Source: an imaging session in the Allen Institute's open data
# A mouse sits still, its deeper visual neurons halve their response to change, and it keeps catching the changes

For most of an hour, this mouse ran on a wheel while watching for a picture to change. For 13 of those minutes, mostly near the start and near the end, it sat still with a narrowed pupil and went on working. The same neurons can therefore be compared in the same task in two bodily states.

Excitatory cells about 275 micrometres below the cortical surface, above all in two higher visual areas, gave the strongest signal that the picture had changed. When the mouse sat still, the response at that depth fell by half, while cells 100 micrometres above kept most of theirs. Yet the mouse caught 89% of changes in both states, and it answered faster when still. The most conspicuous task signal in these circuits may be larger than the task requires.

The two depths differed in other ways too. The upper fields held most of the cells that respond when a picture disappears. The deep fields of two higher visual areas held many cells that pictures silence.

## The circuit and the experiment

Primary visual cortex (V1) feeds a ring of higher visual areas. The lateral area (LM) is an early stage among them, the anterolateral area (AL) is further along, and the anteromedial area (AM) borders parietal cortex, where vision meets movement. Excitatory neurons carry the signals between these areas.

In this Allen Institute session, the excitatory neurons of a head-fixed, seven-month-old female mouse expressed the calcium indicator GCaMP6f. Seven fields were imaged together, about 11 times a second. The "upper" fields lay at 165–175 micrometres in V1, LM and AL and held 302 cells. The "deep" fields lay at 275 micrometres in those areas and in AM and held 240. Deep is a relative term here, probably meaning lower layer 2/3 or the top of layer 4. The counts exclude 20 likely duplicates, mostly AL cells seen at both depths.

One of eight natural images flashed for a quarter of a second, followed by half a second of grey. It repeated until another image replaced it, and a lick after that change earned water. A premature lick restarted the wait, and this eager mouse cut short 648 of its 848 trials that way. There were 176 changes, and 186 flashes were omitted without warning. The mouse had learned the task on a different image set and had seen this one in four earlier sessions. Grey screens came before and after the task, and a short film closed the session.

"Activity" below means the summed size of detected calcium events, a stand-in for bursts of spikes. Unless stated otherwise, it covers roughly the first half second after an image appears. Error bars are 95% intervals across trials.

## 1. Stillness halves the deep response to a change

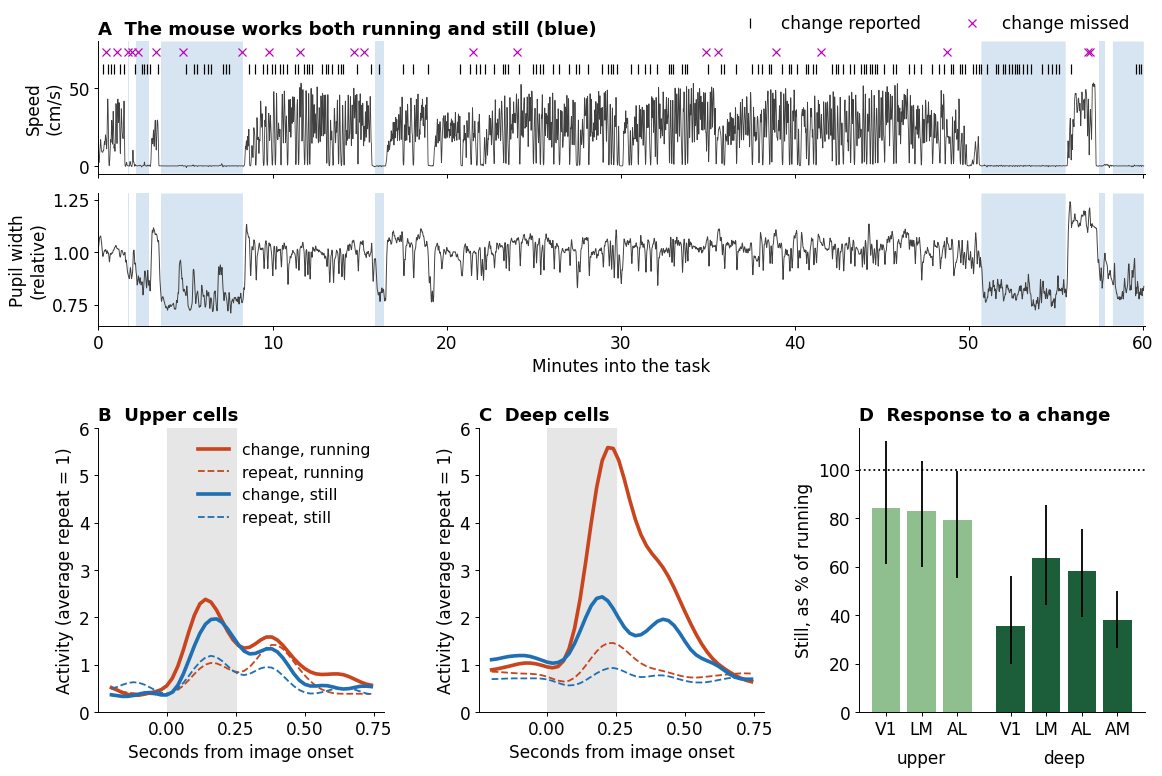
The mouse reported 116 of 130 changes while running and 34 of 38 while still. Its pupil was 21% narrower when still. It made somewhat more false licks then, on 18% of repeated flashes against 13%. Its median reaction time fell from 0.48 to 0.37 seconds, perhaps because it no longer had to brake before licking.

For the same images, deep cells in the still mouse reached only 51% of their running response to a change (interval 39–63%). All four deep fields fell: V1 to 36%, LM to 64%, AL to 58% and AM to 38%. Without AM, which also responds to braking, the figure was 57%. The upper cells kept 82% (64–96%). The deep signal survived in weakened form, with changes evoking 2.4 times the activity of repeats instead of 3.5 times.

Fatigue or a fading indicator cannot explain this, because the deep response was low in both the early still periods (45%) and the late ones (56%). Performance differed a good deal between the two. Early on the mouse caught 81% of changes with 25% false licks, and late it caught every change with 13% false licks. A weak deep response thus accompanied both mediocre and excellent work.

A shift of focus is also unlikely. Deep cells kept their resting brightness to within about 1%, and on a grey screen they were about as active or more active when the mouse was still. The loss was present during the flash itself, before the mouse licked. It also remained after stricter removal of the glow from surrounding axons and dendrites, the neuropil (deep cells 41%, upper cells 84%). The contrast between depths is less secure than the deep loss itself, since five cells supply a third to a half of each field's response.

Running is known to boost visual responses. In V1 its effect varied with depth in inhibitory neurons, though not detectably in excitatory ones (Dipoppa and colleagues, Neuron, 2018). Mice also tend to perform best at intermediate arousal (Hulsey and colleagues, Cell Reports, 2024). A plausible reading is that running and arousal amplify the deep cells beyond what these easy picture changes demand. But the eye also rested in a different position during stillness, moving the pictures across the cells' receptive fields, and at both depths the pattern of responding cells partly changed. This session cannot separate running, arousal and gaze.

## 2. The change signal is strongest in deep AL and AM, and is specific to the picture

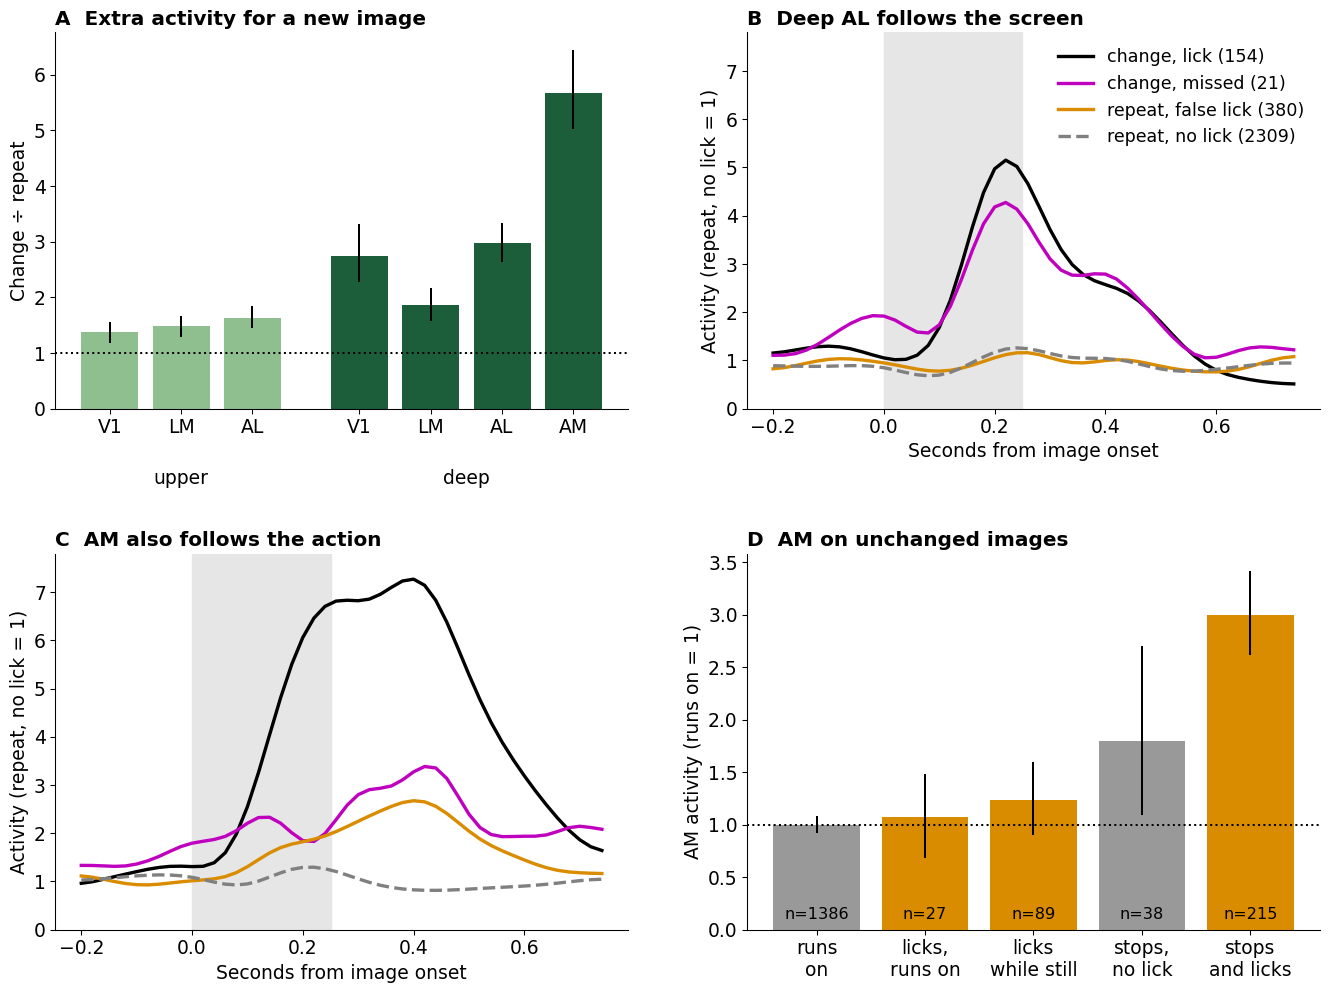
A changed image evoked 1.4 to 1.6 times the activity of a repeat in the three upper fields. The ratio was 2.7 in deep V1, 1.9 in deep LM, 3.0 in deep AL and 5.7 in AM. Of 43 cells with individually reliable enhancement, 25 lay in deep AL and AM. That is 19% of the cells there, against 4% elsewhere.

The exact ratios depend on the measure. With stricter neuropil removal they were 0.9 to 1.3 in the upper fields, about 1.4 in deep V1 and LM, 2.4 in deep AL and 3.4 in AM. Timing matters as well. Upper V1 and LM had a real but brief enhancement, 2.4-fold and 2.0-fold during the flash itself, not far from the 3.1-fold and 2.0-fold of the fields beneath them. It peaked at about 0.13 seconds, against 0.21 to 0.26 seconds in deep V1, LM and AL. Only in AL was the deep field clearly ahead on every measure, and there was no smooth climb from V1 upward.

The enhanced cells in deep AL and AM did not announce every change alike. Their two favourite images accounted for 71% of their extra activity on held-out trials, where indifference would give 25%. Each cell marked the arrival of particular pictures. By the next flash, activity in these fields was back at the repeat level. Stopping to drink may have hastened that fall, since after missed changes it was still about double.

Adaptation specific to each image would produce this pattern. Inputs used by the repeated picture weaken, and a different picture arrives through rested ones. A network with such depressing synapses reproduces both neural responses and mouse errors in this task (Hu and colleagues, PLoS Computational Biology, 2021). Depression compounded from area to area could explain the larger signal in AL and AM, but no synapses were measured here. It would not explain why the deep cells peaked later, since feedforward input usually reaches the middle layers first.

## 3. Deep AL follows the screen, while AM also follows the act of stopping

The mouse's mistakes separate the two strongest fields. Relative to an ignored repeat, deep AL was 3.0 times as active on reported changes and 2.6 times as active on the 21 missed ones. On 380 false licks to an unchanged image it did not rise at all. Deep AL registered what happened on the screen whether or not the mouse licked.

AM was 6.0 times as active on reported changes. On misses it was 3.3 times as active as on repeats of the same images, or 2.6 times without three misses that were really just late licks. On false licks its activity rose 1.9-fold, with image and prior running speed matched. The other six fields stayed at 0.8 to 1.0, which argues against a general artefact of brain movement. Six of the 65 AM cells supplied about two thirds of the rise, and the remainder rose only about 1.3-fold.

This looks like a decision signal, and choice signals are known in neighbouring parietal cortex (Pho and colleagues, Nature Communications, 2018). But it depended on how the mouse moved. When the mouse braked from a run and licked at an unchanged image, AM activity tripled. When it licked without slowing, or licked while already still, AM barely responded (1.1-fold and 1.2-fold). Hard stops without a lick gave 1.8-fold. AM began to rise about 0.3 seconds before the lick, when the wheel was already slowing.

AM therefore seems to combine a visual change signal with one tied to interrupting a run. The second could be a copy of the motor command or sensory feedback from braking. Braking is not the whole of the AM response, because real changes evoked 2.8 times the activity of false licks.

## 4. A few cells carry most of the news about both the picture and the change

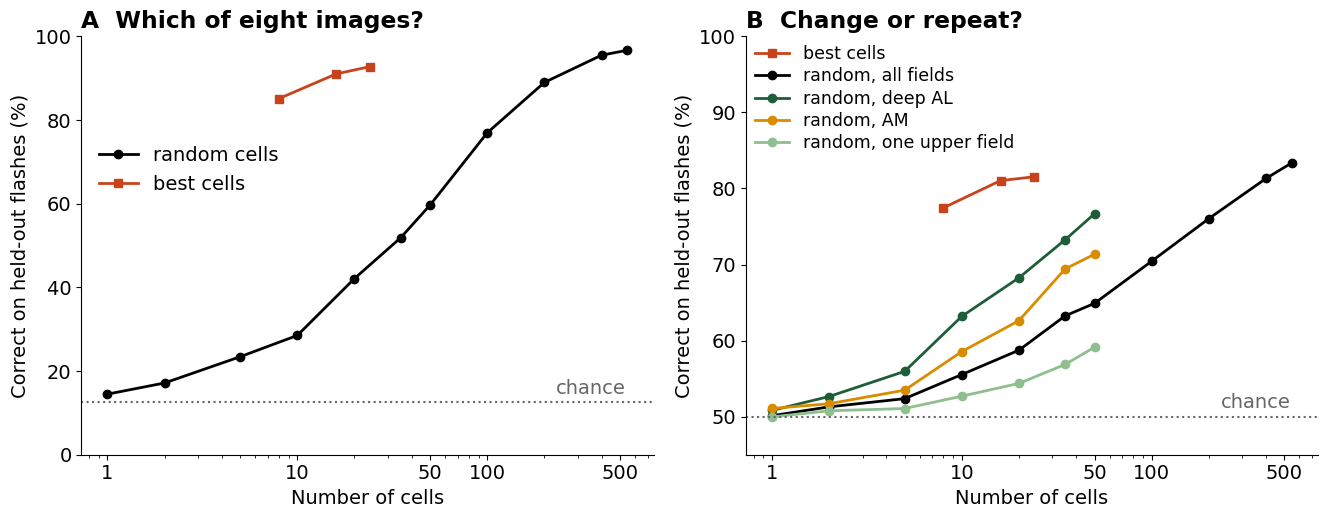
A linear readout of all the cells' fluorescence identified the image on 97% of held-out flashes, where chance is 12.5%. Fifty random cells gave 60% and 100 gave 77%. Just eight cells, one chosen for each image on separate trials, gave 85%, helped by calcium lingering from earlier repeats; on a picture's first flash they gave 67%. The whole population read the new image correctly on all 21 missed changes, so those misses were not failures to represent the picture in visual cortex.

Telling a change from the preceding repeat, using only the first third of a second, was harder. All cells together reached 83%, where chance is 50%. Yet eight well-chosen cells, mostly in deep AL, gave 77%, as much as 200 random ones. Fifty random deep AL cells also gave 77%, fifty AM cells 71%, and fifty cells from an upper field about 59%. The whole population scored 87% during running and 68% during stillness. The mouse showed no matching loss, presumably because it draws on far more neurons than were sampled.

Sparse, narrow tuning probably explains why the choice of cells matters so much. Only 139 cells (26%) responded reliably to the appearance or disappearance of a task image, so a random sample is mostly uninformative. Many of the others were probably tuned to something else. The closing film reliably drove 32% of them, not far below its 40% among the image-driven cells. In deep V1, the task images drove 5 of 58 cells and the film drove 18.

## 5. Other cells respond when a particular picture disappears

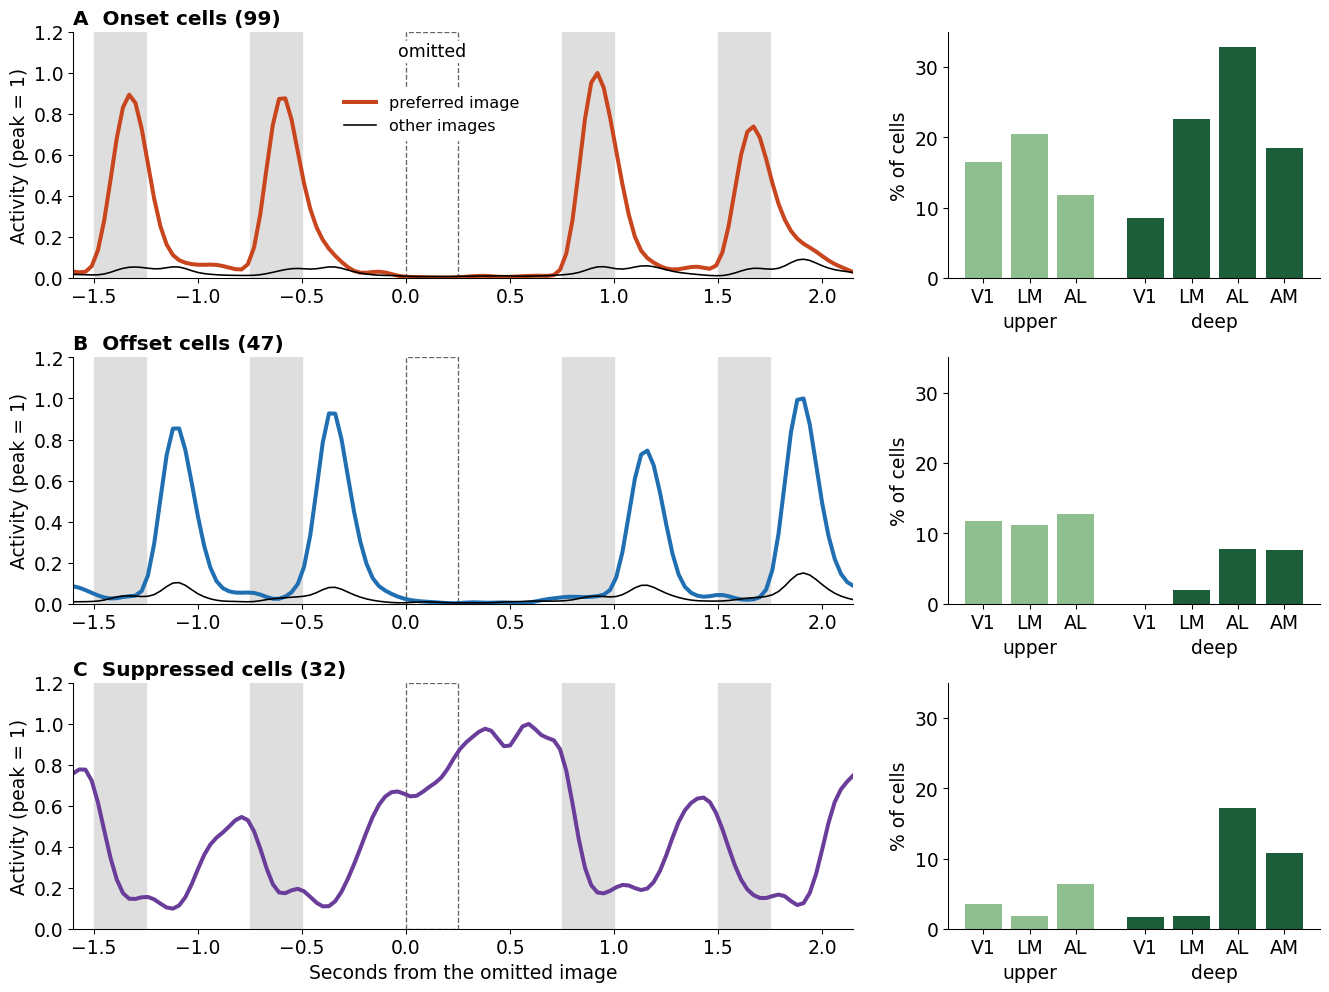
Ninety-nine cells responded to image onset, 83 of them to only one image. Forty-seven responded after the image ended, 30 of them to only one image. Seven cells belonged to both groups, about as many as chance would give. These counts come from flashes without licking, and a looser criterion finds about 130 onset cells. Scrambling the flash times produced no cells of either kind.

Strong onset responses reached half height 0.11 seconds after the picture appeared. Strong offset responses did so 0.10 seconds after it vanished. Offset cells were not keeping time with the rhythm: when a flash was omitted, their activity fell below 1% of its usual level.

In V1 and LM they were almost confined to the upper fields, with 22 of 192 cells against 1 of 111 deep cells. The difference was small in AL, at 13% against 8%. In upper V1 and AL, offset cells were roughly as numerous as onset cells.

Upper offset cells gained nothing from a change. They gave 0.7 times their repeat response, whereas upper onset cells gave 2.2 times. They also fell to about half on false licks, so braking may have masked an enhancement. During stillness they fell to a third, which shows that the upper fields are not immune to state.

The return to grey is itself a patterned stimulus, because dark parts of the picture brighten and bright parts darken. A cell tuned to that reversed pattern would fire at offset with an ordinary visual delay, as these did. Rebound from image-specific inhibition is another candidate. All flashes had the same length, so a long fixed delay from onset cannot be strictly excluded.

## 6. Pictures suppress a third group, which fills the gaps

Thirty-two cells (6%) ran in opposite phase to the flashes. An image cut their activity to about 13% of its preceding level, and they recovered during the grey interval. They made up 14% of cells in deep AL and AM and 3% elsewhere. The fields with the strongest change signal thus also had the most suppression.

When a flash was omitted, these cells kept climbing until the next picture shut them off. They reached a median 2.6 times their average over a normal cycle. Across all fields, 25 cells were reliably more active during omissions, and 14 of them belonged to this suppressed group. AM as a whole was 1.4 times as active during an omission as during a repeated picture, while LM fell to about half.

In the ten seconds after the task's last flash, the suppressed group roughly doubled its activity, mostly through three cells, and the onset cells lost nearly 90% of theirs.

Release from inhibition is the simplest explanation, since the climb began before the missing picture was due. It may be incomplete, because activity during omissions was about twice that on a prolonged grey screen. That excess could be rebound or expectation. Similar ramps are known in VIP inhibitory neurons viewing familiar images, and were reported to be rare in excitatory cells (Garrett and colleagues, eLife, 2020). Here they were rare in V1 and LM but a sizeable minority in deep AL and AM.

## 7. A skipped flash fools upper V1 and the mouse more than deep AL

To notice a change, the circuit must retain something about the previous picture. Detected activity held it only briefly. On flashes followed by an omission, the image could be read out 69% of the time while it was on the screen and 51% just afterwards. Accuracy fell to 23% by the end of the normal gap and to about chance a second after onset. Weak sustained firing could have gone undetected, but there was no sign of a strong lasting trace.

The mouse licked at only 6% of omissions. It licked at 44% of the unchanged pictures that followed them, against 14% of ordinary repeats. Hu and colleagues found nearly the same rate and attributed it to synapses recovering during the longer gap.

Upper V1 fits that account best. Its early response to the returning picture was 2.0 times a normal repeat, close to the 2.4 times evoked by a true change, though only about 1.5 times the flash just before the gap. Deep AL does not fit: it gave 1.2 times a normal repeat, against 3.4 times for a true change. The other fields gave 1.1 to 1.9 times. One guess is that adaptation wears off within about a second in upper V1 and lasts longer in deep AL. Deep AL then treats the returning picture as old, even though the mouse often responds as if it were new.

## What this session suggests

Deep AL carried the most readable report of a change, yet it parted company with behaviour in several ways. It responded to changes the mouse missed, stayed quiet during false licks, largely ignored the pictures after omissions, and weakened during stillness while the mouse kept succeeding. The decision is therefore unlikely to be a fixed threshold on this population's activity. Downstream circuits may scale their threshold with the animal's state. They might instead lean on the earlier signal of the upper cells, although in stillness those reported a change no better than the deep cells (66% against 68%).

Both ideas are guesses from one mouse, with at most one field at each depth in each area and no manipulation of the circuit. Silencing deep AL during running and during stillness would test whether the mouse needs its change signal in either state.

